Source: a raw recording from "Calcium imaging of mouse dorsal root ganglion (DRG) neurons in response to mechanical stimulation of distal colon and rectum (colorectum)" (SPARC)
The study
The authors image dorsal root ganglia (DRG) ex vivo, still connected to the colorectum, to characterise how colorectal afferents respond to mechanical and chemical stimuli and where their cell bodies lie.

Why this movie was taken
It is one of many recordings, not chosen for what it shows, and may be uneventful. L5 DRG, female mouse, 17.5 weeks, zymosan group. The stimulus, read from the file name, is mucosal shear (fluid flow along the colorectal lining; 20-30 ml/min in the record); onset times are not recorded. VGLUT2 sensory neurons express GCaMP6f (brighter when calcium rises); only a small share of a ganglion's neurons serve the colon. Widefield; 175 frames, 0 to about 35 s (timed from this mouse's other recordings), one frame in 12 kept, so brief events can be missed. Scale unknown. Top: fluorescence as deposited, reduced in size. Bottom: same field, aligned, showing each spot's rise over baseline relative to its surroundings (black none, white 4%), lightly smoothed; it hides field-wide changes, and focus shifts, movement or debris can light it up. Rings or crescents there during tissue shifts are probably dust. "Lyr2" is not explained.

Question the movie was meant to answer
Do any neurons in this ganglion change their calcium signal during the recording, and if so where and when?

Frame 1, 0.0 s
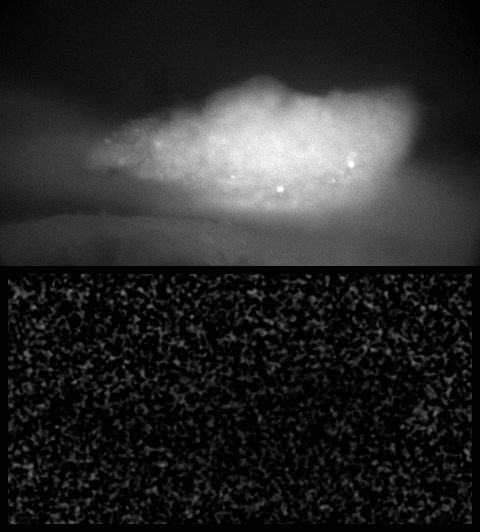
The L5 ganglion holds the cell bodies of sensory neurons whose single axon splits, one branch running to peripheral tissue and the other to the spinal cord. In the few that innervate the colorectum, shear along the lining should deform the endings, open mechanically gated channels and start action potentials. When spikes invade the cell body, voltage-gated calcium channels open, calcium binds GCaMP6f, and the VGLUT2 neuron brightens within a fraction of a second, then fades over about a second or more as calcium is cleared. The recording asks whether fluid flow recruits any of these neurons; in other work, zymosan inflammation sensitises colorectal afferents, so thresholds may be lowered here.

At this moment the ganglion appears to be at rest. Its broad glow is summed baseline GCaMP6f fluorescence from many stacked cell bodies, plus tissue autofluorescence, so individual somata are resolved mainly at the tapered end and along the lower margin. A few compact spots there are already bright; they may be neurons with high resting calcium, perhaps injured during dissection, or autofluorescent material, and brightness alone does not show firing. The rise map contains only fine noise, with no soma-sized focus, so no neuron is detectably responding yet.

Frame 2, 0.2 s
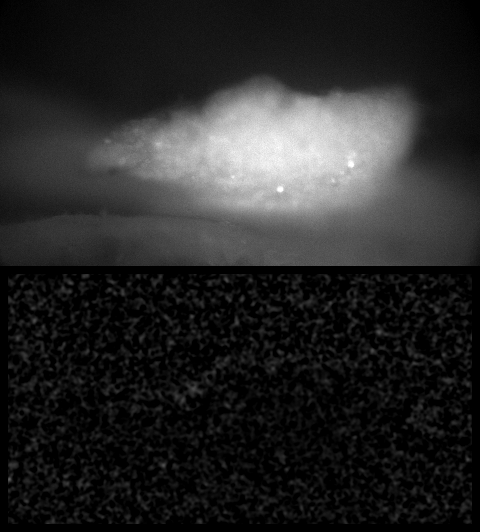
The ganglion is still essentially at rest: no VGLUT2 cell body shows a calcium rise that stands out from the noise. The only new feature in the rise map is a faint, diffuse streak along the upper margin of the ganglion, from the tapered part toward its central bulge. A responding neuron should give a compact, soma-sized focus, whereas this streak is brightest beside a blurred dark speck that lies between the tapered end and the bulge. The ganglion itself has moved by less than 0.1% of its length, so a small change at the speck explains the streak better than firing or a shift of the whole tissue, although weak activity in out-of-focus cells cannot be excluded from one frame.

The compact bright spots along the lower margin keep their brightness and have no matching rise, so their glow is a steady property of those cells or deposits, not a response now under way. With flow onset unknown, this quiet may simply precede the stimulus.

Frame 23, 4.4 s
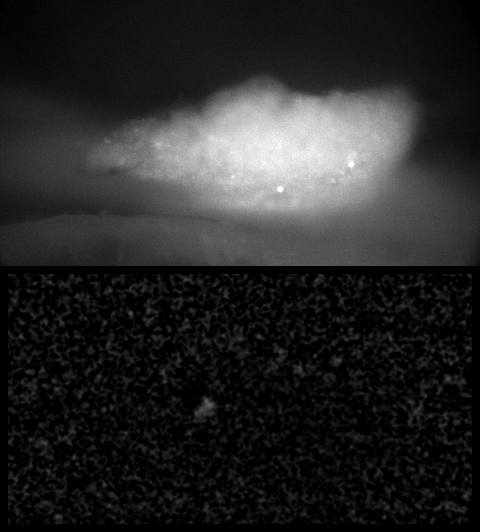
The ganglion still shows no convincing calcium response. At 4.4 s a compact, roughly soma-sized focus lights up where the tapered end meets the central bulge, at only a fraction of the 4% scale, and alone it could pass for a firing neuron. But its history argues against this: from 0.8 s a faint rise sat just beside it, paired with a dark patch, vanished at 2.4 s, returned by 3.0 s, and has now swapped places with the dark patch within about 0.4 s. A GCaMP6f transient should brighten one fixed cell body and then decay.

The pair straddles a blurred dark speck, while the ganglion as a whole stays still to within 0.1% of its length and the lower-margin spots keep their sharpness. A small object wavering on or above the surface, probably debris stirred by the bath, therefore fits better than movement of the tissue or of focus. A weak response in a deeper neuron remains possible; a rise that stays in place and then decays would favour it.

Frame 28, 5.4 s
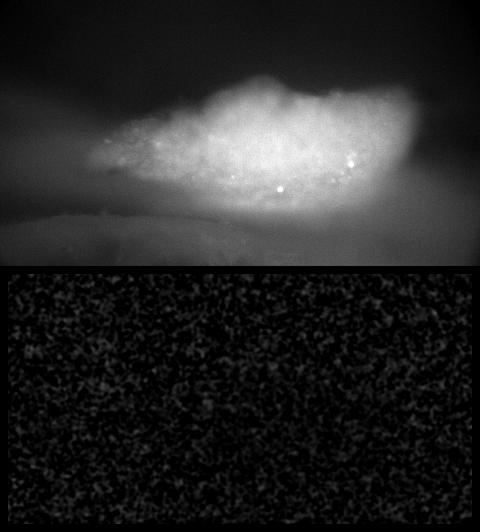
The ganglion remains at its quiet baseline, and still no VGLUT2 neuron has given a convincing calcium response. The small focus between the tapered end and the bulge holds at 4.6 s, shrinks and dims by 4.8 s, and is almost lost in the noise by 5.0 s, with only a weak flicker at 5.4 s and without spreading or recruiting neighbours. Fading in place is what a neuron would do, but a wavering speck returning to its former position would fade where it stands too.

The decline takes about 0.4 s, somewhat fast for calcium clearance from a soma: in a closely matching preparation GCaMP6f needed 1 to 2 s to return to baseline (PMC6513768), though a weak signal sinks into noise early. The ganglion has not moved detectably and the lower-margin spots have not changed focus. With the earlier bright-dark reversal, a speck remains the better explanation; a brief response in one deep neuron is not excluded.

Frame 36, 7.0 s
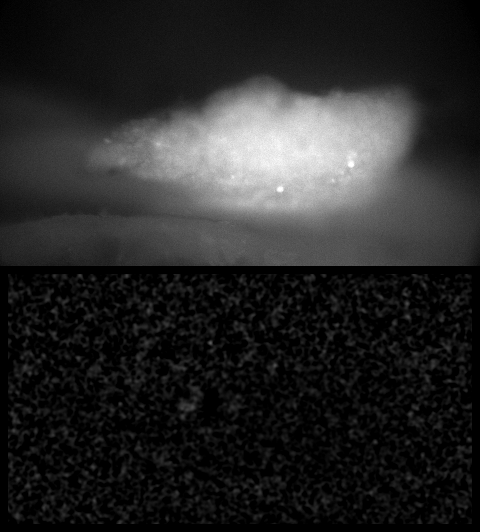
The ganglion is still at rest: no VGLUT2 cell body shows a calcium rise that could be read as a response. The bright-dark pair between the tapered end and the bulge appears at 6.0 s, weakens by 6.2 to 6.4 s, and returns at 6.8 to 7.0 s. The rise now lies on the tapered side, and the dark patch sits where the focus was at 4.4 s, so the pair has flipped back.

Such quick losses are hard to square with calcium clearance from a soma and GCaMP6f's own decay. Alternating gain and loss on opposite sides fits a dark speck wavering over the tissue, which weakens the deep-neuron alternative further. The ganglion itself stays in place, so neither the colon nor the attached nerves are pulling on it detectably; local currents in the bath probably move the speck. Elsewhere, including the bright lower-margin spots, no soma-sized rise appears.

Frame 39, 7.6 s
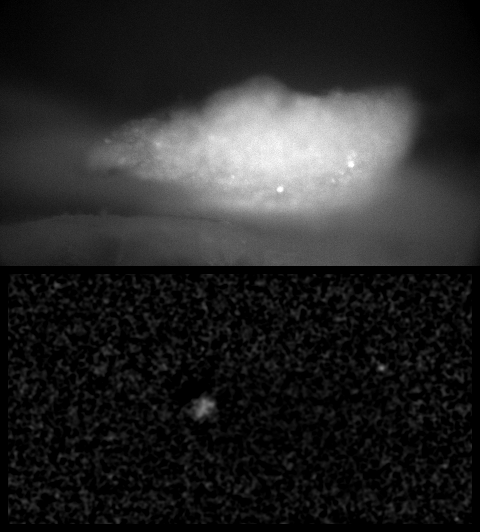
A VGLUT2 neuron near the upper margin of the ganglion's blunt end is probably beginning to fire. A compact focus just emerges there at 7.2 to 7.4 s and is clear by 7.6 s, about 2% brighter than the tissue around it. It has no dark partner, and the ganglion is still to within 0.1% of its length, so the steep tissue border has not simply slid across the spot. The rise is small, so persistence in place followed by gradual decay would strengthen the case.

The larger signal between the tapered end and the bulge flares too, shifting toward the bulge by 7.2 s, brightening sharply by 7.4 s and holding at 7.6 s at perhaps half the 4% scale. A spike burst could load a soma this quickly, but the dark patch has swung from the bulge side of the rise to its upper side, toward the tapered end. Calcium entry in one cell would not make its neighbour's loss circle around it, whereas a speck wavering over stationary tissue would.

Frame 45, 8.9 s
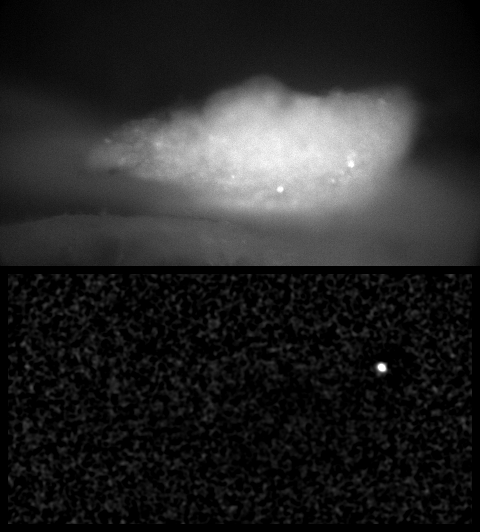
One VGLUT2 neuron near the upper margin of the ganglion's blunt end is now very probably firing. Its focus stays fixed and compact while it climbs from barely above noise to the 4% ceiling by about 8.2 to 8.4 s. In the deposited fluorescence the cell keeps climbing behind that ceiling, from about 2% over its surroundings at 7.6 s to 5% at 7.8 s and nearly 13% at 8.9 s. A rise lasting over a second suggests a train of spikes, each admitting calcium before the last load is cleared, rather than one spike; in a closely matching preparation, transients begin to sum above 0.5 Hz (PMC6513768).

The spot also emerges in the raw fluorescence with no dark partner, while the speck signal between tapered end and bulge fades away. The ganglion has not moved, and the lower-margin spots stay silent, making movement or a focus shift unlikely. No neighbours join in. Shear may be driving this cell, but without an onset time, spontaneous firing or a non-colonic target remains possible.

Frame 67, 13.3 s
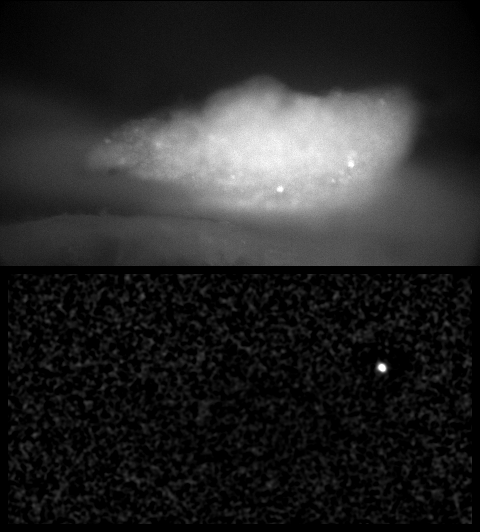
The responding VGLUT2 neuron keeps firing, but in two waves rather than at a steady rate. Its soma-sized focus near the upper margin of the blunt end stays in place at the 4% ceiling throughout, yet in the deposited fluorescence the cell peaks near 14 to 15% at about 10 s, sags to about 11% by 12 s, and swells again to nearly 14% at 12.9 to 13.1 s. One early burst followed by clearance cannot make calcium rise again, so new spikes probably arrived at about 12.5 s; release from internal stores is a less likely alternative.

At 10.7 s the whole ganglion moves by about 0.2% of its length and stays there. In a distension recording of this ganglion, similar displacements come in four bouts of about 5 s, as its pressure steps should, so this one probably marks flow reaching the colorectum. If so, the neuron began about 3 s too early to be answering that flow, though the second wave could be. The speck signal flickers at 10.1 to 10.3 s and 11.7 to 11.9 s without matching the neuron. No other cell joins in.

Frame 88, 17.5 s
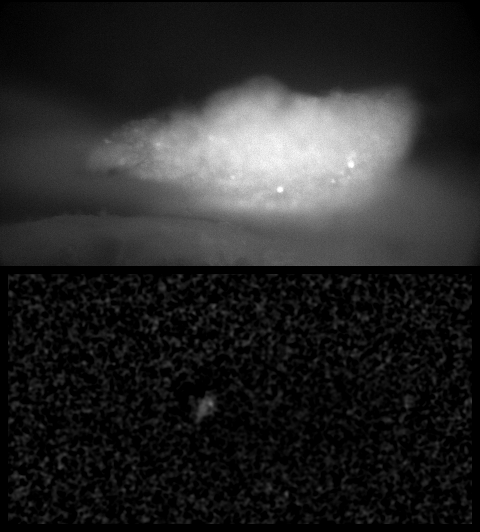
The VGLUT2 neuron near the upper margin of the blunt end has probably slowed its firing over several seconds and is clearing its calcium. In the deposited fluorescence it falls from about 13% over its surroundings at 13.3 s to 7% by 14.7 s, pauses near 4.5% from 15.1 to 15.7 s, and reaches about noise level by 17.1 s, staying in place throughout. A fixed cell that decays gradually is what real calcium activity predicts.

In a closely matching preparation, GCaMP6f returned to baseline within 1 to 2 s of a spike (PMC6513768). This decline takes nearly 4 s and has a shoulder, so a few late spikes probably slowed it, although heavy loading or mitochondrial release could also prolong it. The ganglion keeps its displaced position; if that marks continuing flow, the ending has adapted or the train was spontaneous.

At 17.5 s the speck signal between tapered end and bulge returns with its dark partner, without a matching shift of the ganglion. A barely visible spot at the blunt end's outer border is too weak to call a response.

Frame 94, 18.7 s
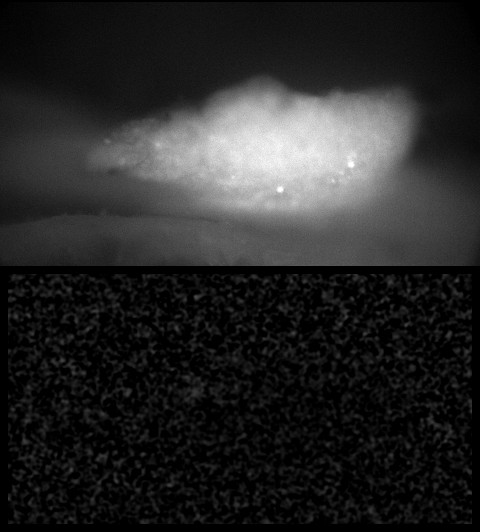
The responding VGLUT2 neuron is nearly silent, its calcium back close to baseline. A faint trace, only 1 to 2% over its surroundings, shows at its site near the blunt end's upper margin from 17.5 to about 18.3 s and is gone by 18.5 to 18.7 s. In other work single spikes usually gave more than 3% (PMC6513768), so this may be a last spike blurred by depth, the tail of clearance, or noise. Firing has therefore stopped or become too sparse to show, though this cannot separate the end of flow from adaptation of the ending.

Between tapered end and bulge, the speck signal strengthens by 17.7 to 17.9 s with its dark partner, fades from 18.1 s and is nearly gone by 18.5 s; at 18.7 s only a faint, diffuse rise remains, displaced toward the former dark patch. The ganglion holds its position, so the speck is moving and not the tissue. The faint spot at the blunt end's outer border does not persist, so it was probably noise.

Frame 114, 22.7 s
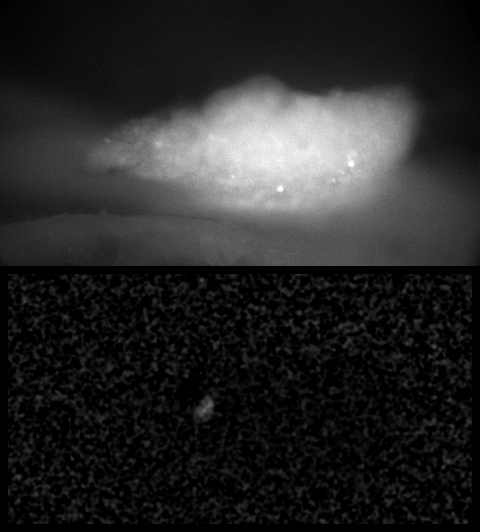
The ganglion rests, and the one responding VGLUT2 neuron stays quiet, with no rise above noise at its site near the blunt end's upper margin through 22.7 s. After its train the cell has therefore been silent, or nearly so, for about 4 s, with no sign of repeated bursting so far. The ganglion still sits in the position it took at 10.7 s; if that reflects continuing flow, then steady flow alone is not enough to keep this cell firing.

From 19.3 to 21.3 s no cell body stands out anywhere; the speck between tapered end and bulge flickers at 19.7 to 19.9 s. Its signal reappears on the tapered side at 21.7 to 22.1 s, with the dark partner toward the bulge, and by 22.7 s the two have swapped sides. Calcium in one soma cannot change places like this. The lower-margin spots do not become sharper, so a change of focus is not needed to explain it.

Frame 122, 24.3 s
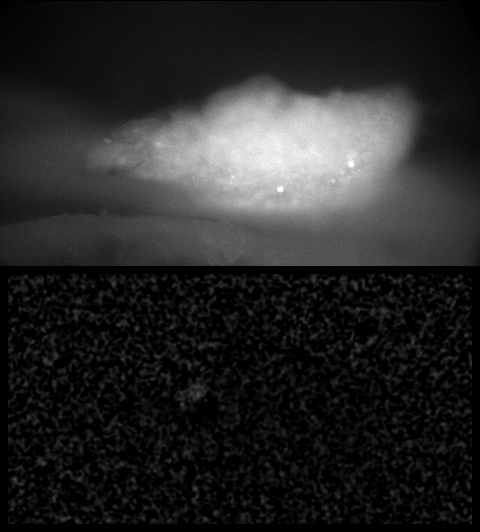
The responding VGLUT2 neuron still does not fire again. Near the blunt end's upper margin, no calcium rise stands out from noise through 24.3 s, about 6 s after the last trace of its activity. The ganglion keeps the position it took at 10.7 s, so if flow continues, the ending has probably adapted to it or never depended on it.

The speck signal between tapered end and bulge holds from 22.7 to 23.7 s, dims by 23.9 s, and is nearly gone at 24.1 s. At 24.3 s it returns faintly toward the tapered end's upper side, with loss of signal where the rise had been. This reversal, with no matching shift of the ganglion, fits a wavering speck and not calcium clearance in one soma. No other neuron joins in.

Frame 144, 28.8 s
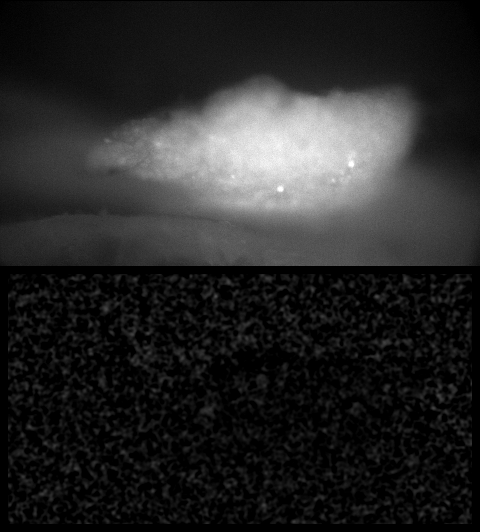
The responding VGLUT2 neuron stays quiet, with no calcium rise above noise at its site near the blunt end's upper margin through 28.8 s. More than 10 s of silence makes its earlier activity look like a single episode in this record; whether the ending adapted or the activity was spontaneous remains open.

Between tapered end and bulge, the speck signal is lost by 25.1 s, flickers on the bulge side at 25.8 to 26.0 s, moves to the tapered side at 26.4 to 27.0 s, swaps back at 27.4 s and fades again by 28.0 s, with no matching shift of the ganglion.

A second, weak soma-sized focus appears inside the central bulge at 27.4 s and stays roughly in place through 28.8 s, outlasting most of the speck signal. It averages under 1% in the deposited fluorescence, where single spikes in other work usually gave more than 3% (PMC6513768). It could be another neuron, perhaps deep and blurred by scattering, but the bulge above it darkens diffusely at 26.6 and 28.8 s, so a local change in the tissue or focus is at least as likely. A climb independent of the speck would favour firing.

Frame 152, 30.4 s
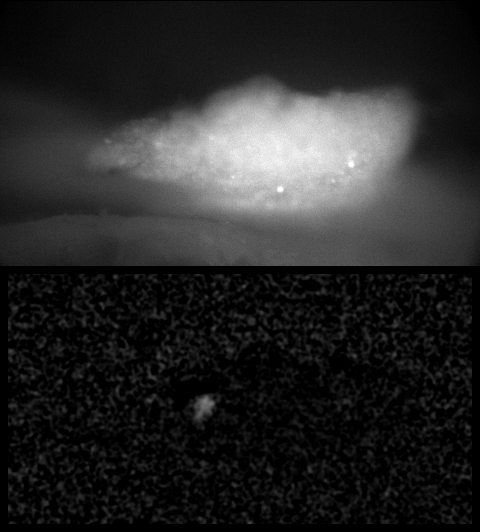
No VGLUT2 neuron is convincingly firing. Between tapered end and bulge, the speck signal is lost in noise by 29.2 s, returns weakly at 29.6 to 29.8 s, then jumps by 30.2 s and is brightest at 30.4 s. That fast rise could suggest a spike burst, but a dark partner opens on its upper side at the same time, much as at 7.6 s. Calcium entering one soma would not dim the tissue beside it, and the ganglion keeps its position with no change in the sharpness of the lower-margin spots, so a wavering speck fits better than a push on the tissue.

The weak focus inside the central bulge is still present at 29.0 s but gone by 29.4 s without ever climbing, so it stays unconfirmed as a neuron.

The responding VGLUT2 neuron shows no sustained rise near the blunt end's upper margin, which extends its silence to about 12 s.

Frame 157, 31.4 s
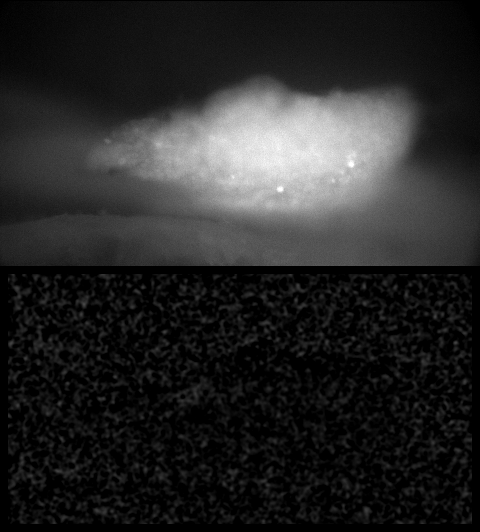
The responding VGLUT2 neuron stays quiet, and no other cell body yet shows a calcium rise that stands out. Its silence now spans about 13 s, while the ganglion still sits in the position it took at 10.7 s. If that position marks flow, the neuron has been unresponsive for more than half of the flow period.

Between tapered end and bulge, the speck signal holds at 30.6 s, dims by 30.8 s and is nearly gone at 31.0 to 31.2 s. By 31.4 s a faint rise lies on its upper side, with loss where the focus had been, a reversal that fits the speck moving back rather than calcium clearance.

A weak haze inside the blunt half at about 30.8 to 31.2 s fades by 31.4 s. It is too diffuse and close to noise to count as a neuronal response.

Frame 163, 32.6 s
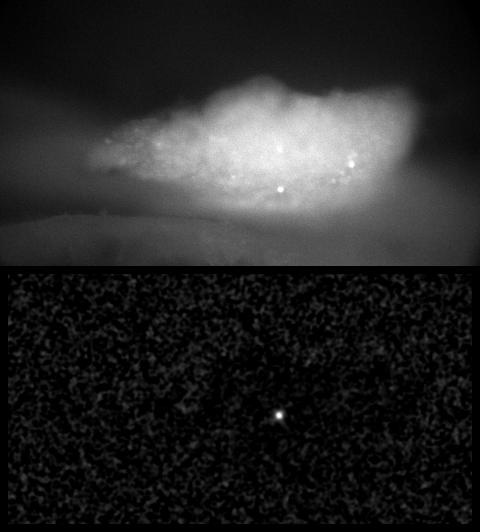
A second VGLUT2 neuron, in the middle of the ganglion, is now very probably firing. Its compact focus is barely visible at 31.6 s, clear by 31.8 s, and climbs in place to about the 4% ceiling by 32.4 to 32.6 s. In the deposited fluorescence the cell jumps to nearly 3% over its surroundings at 31.8 s and reaches about 5% by 32.6 s, as if a first spike or burst were followed by further spikes that add calcium faster than it is cleared.

Movement is a poor explanation: the focus has no dark partner and was absent through the earlier displacement. The ganglion does move back to about its starting position, but at 32.4 to 32.6 s, when the cell was already bright. The lower-margin spots stay unchanged, and the first neuron remains quiet.

If the return marks the end of flow, this cell began to fire just under a second before it, late in a stimulus of some 22 s. The two cells fire at different times, as might happen if their endings occupy different sites or have different thresholds. Flow, its ending or spontaneous activity could be responsible.

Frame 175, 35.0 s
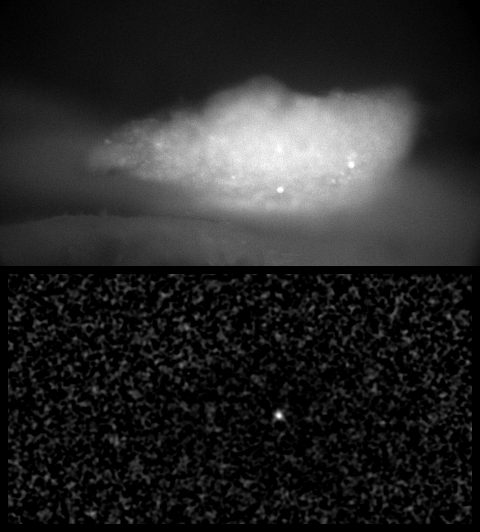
The second VGLUT2 neuron, in the middle of the ganglion, keeps its calcium high and is probably still firing for most of this interval. Its soma-sized focus stays fixed at or near the 4% ceiling through about 34.6 s. In the deposited fluorescence it peaks at about 6% over its surroundings near 33.4 s, holds between 5 and 6%, and stands at about 4.5% at 35.0 s. Firing may be slowing, but that last frame is noisier and the record ends before a decay can be confirmed. A plateau of about 2 s suits continued spiking, though slow clearance after one strong burst is not excluded.

Only a weak crescent flickers at the speck between tapered end and bulge from about 33.4 to 34.6 s, while the neuron's signal holds, and the ganglion now lies still near its starting position. The first neuron stays silent.

The record therefore gives two probable responders, active at about 7.2 to 17 s and from 31.6 s onward. If the displacement from 10.7 to 32.5 s marks flow, the first began before it and the second near its end, so shear is not shown to have started either one.

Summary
The L5 ganglion houses sensory neuron somata, a few of which serve the colorectum. Shear should deform their endings and open mechanically gated channels; spikes reaching the soma admit calcium, which brightens GCaMP6f in VGLUT2 neurons. Until about 7.2 s no response appeared. One neuron, near the blunt end's upper margin, then brightened, passing the 4% display ceiling by 8.2 to 8.4 s. Behind that ceiling it made two waves, peaking near 15% at about 10 s, sagging to 11%, swelling to nearly 14% at 13 s, then fading to about noise level by 17 s. Renewed spiking probably produced the second wave before firing slowed. It stayed quiet afterwards. A second neuron, in the middle of the ganglion, began to brighten at 31.6 s, peaked near 6% at 33.4 s and was still bright at 35.0 s. The ganglion itself was displaced by only about 0.2% of its length, from 10.7 to 32.5 s. The reversing bright-dark signal between tapered end and bulge did not follow that displacement; it probably comes from a dark speck wavering on or above the surface. Most of the ganglion showed no detectable response.

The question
Yes: two neurons very probably changed their calcium signal. The first, near the blunt end's upper margin, was active from about 7.2 to 17 s; frames at 8.9, 13.3 and 15.3 s show it. The second, in the middle of the ganglion, was active from 31.6 s to the end; frames at 32.6 and 35.0 s show it. Both foci were soma-sized, fixed, without dark partners and visible in the raw fluorescence. The movie answers where and when clearly for these cells, but only partly for the whole ganglion, because brief, weak or deep responses could be missed. It does not show that shear caused either response.

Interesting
1. The displacement may time the stimulus. In a distension recording of this ganglion, the tissue is displaced in four bouts of about 5 s, matching the usual pressure steps, and shear recordings show one long displacement of about 20 s. If 10.7 to 32.5 s is the flow here, the first neuron began about 3 s too early and the second just under a second before the end. Confidence is moderate, since displacement could lag the first flow. Logged pump times with repeated flow and no-flow trials would test it.

2. Neither neuron's site brightened detectably in the distension recording, although other cells did. Responding to shear but not distension defines mucosal afferents, yet in one survey only 7 of 791 colorectal afferents lay in L5, all high-threshold muscular (PMC6513768). These cells may be rare mucosal afferents, perhaps sensitised by zymosan, or spontaneously active or non-colonic. Confidence in any label is low; colonic back-labelling and repeated trials would help.

3. The first neuron fired in two waves and took nearly 4 s to fade, against 1 to 2 s for GCaMP6f to recover in that survey. Tapering discharge is likely, though stores or mitochondria could contribute. Colon contractions are a weaker driver than they seem, because the matching preparation already contained nifedipine, a muscle relaxant that also blocks some neuronal calcium channels. Axon recording alongside imaging at the full frame rate would test it.

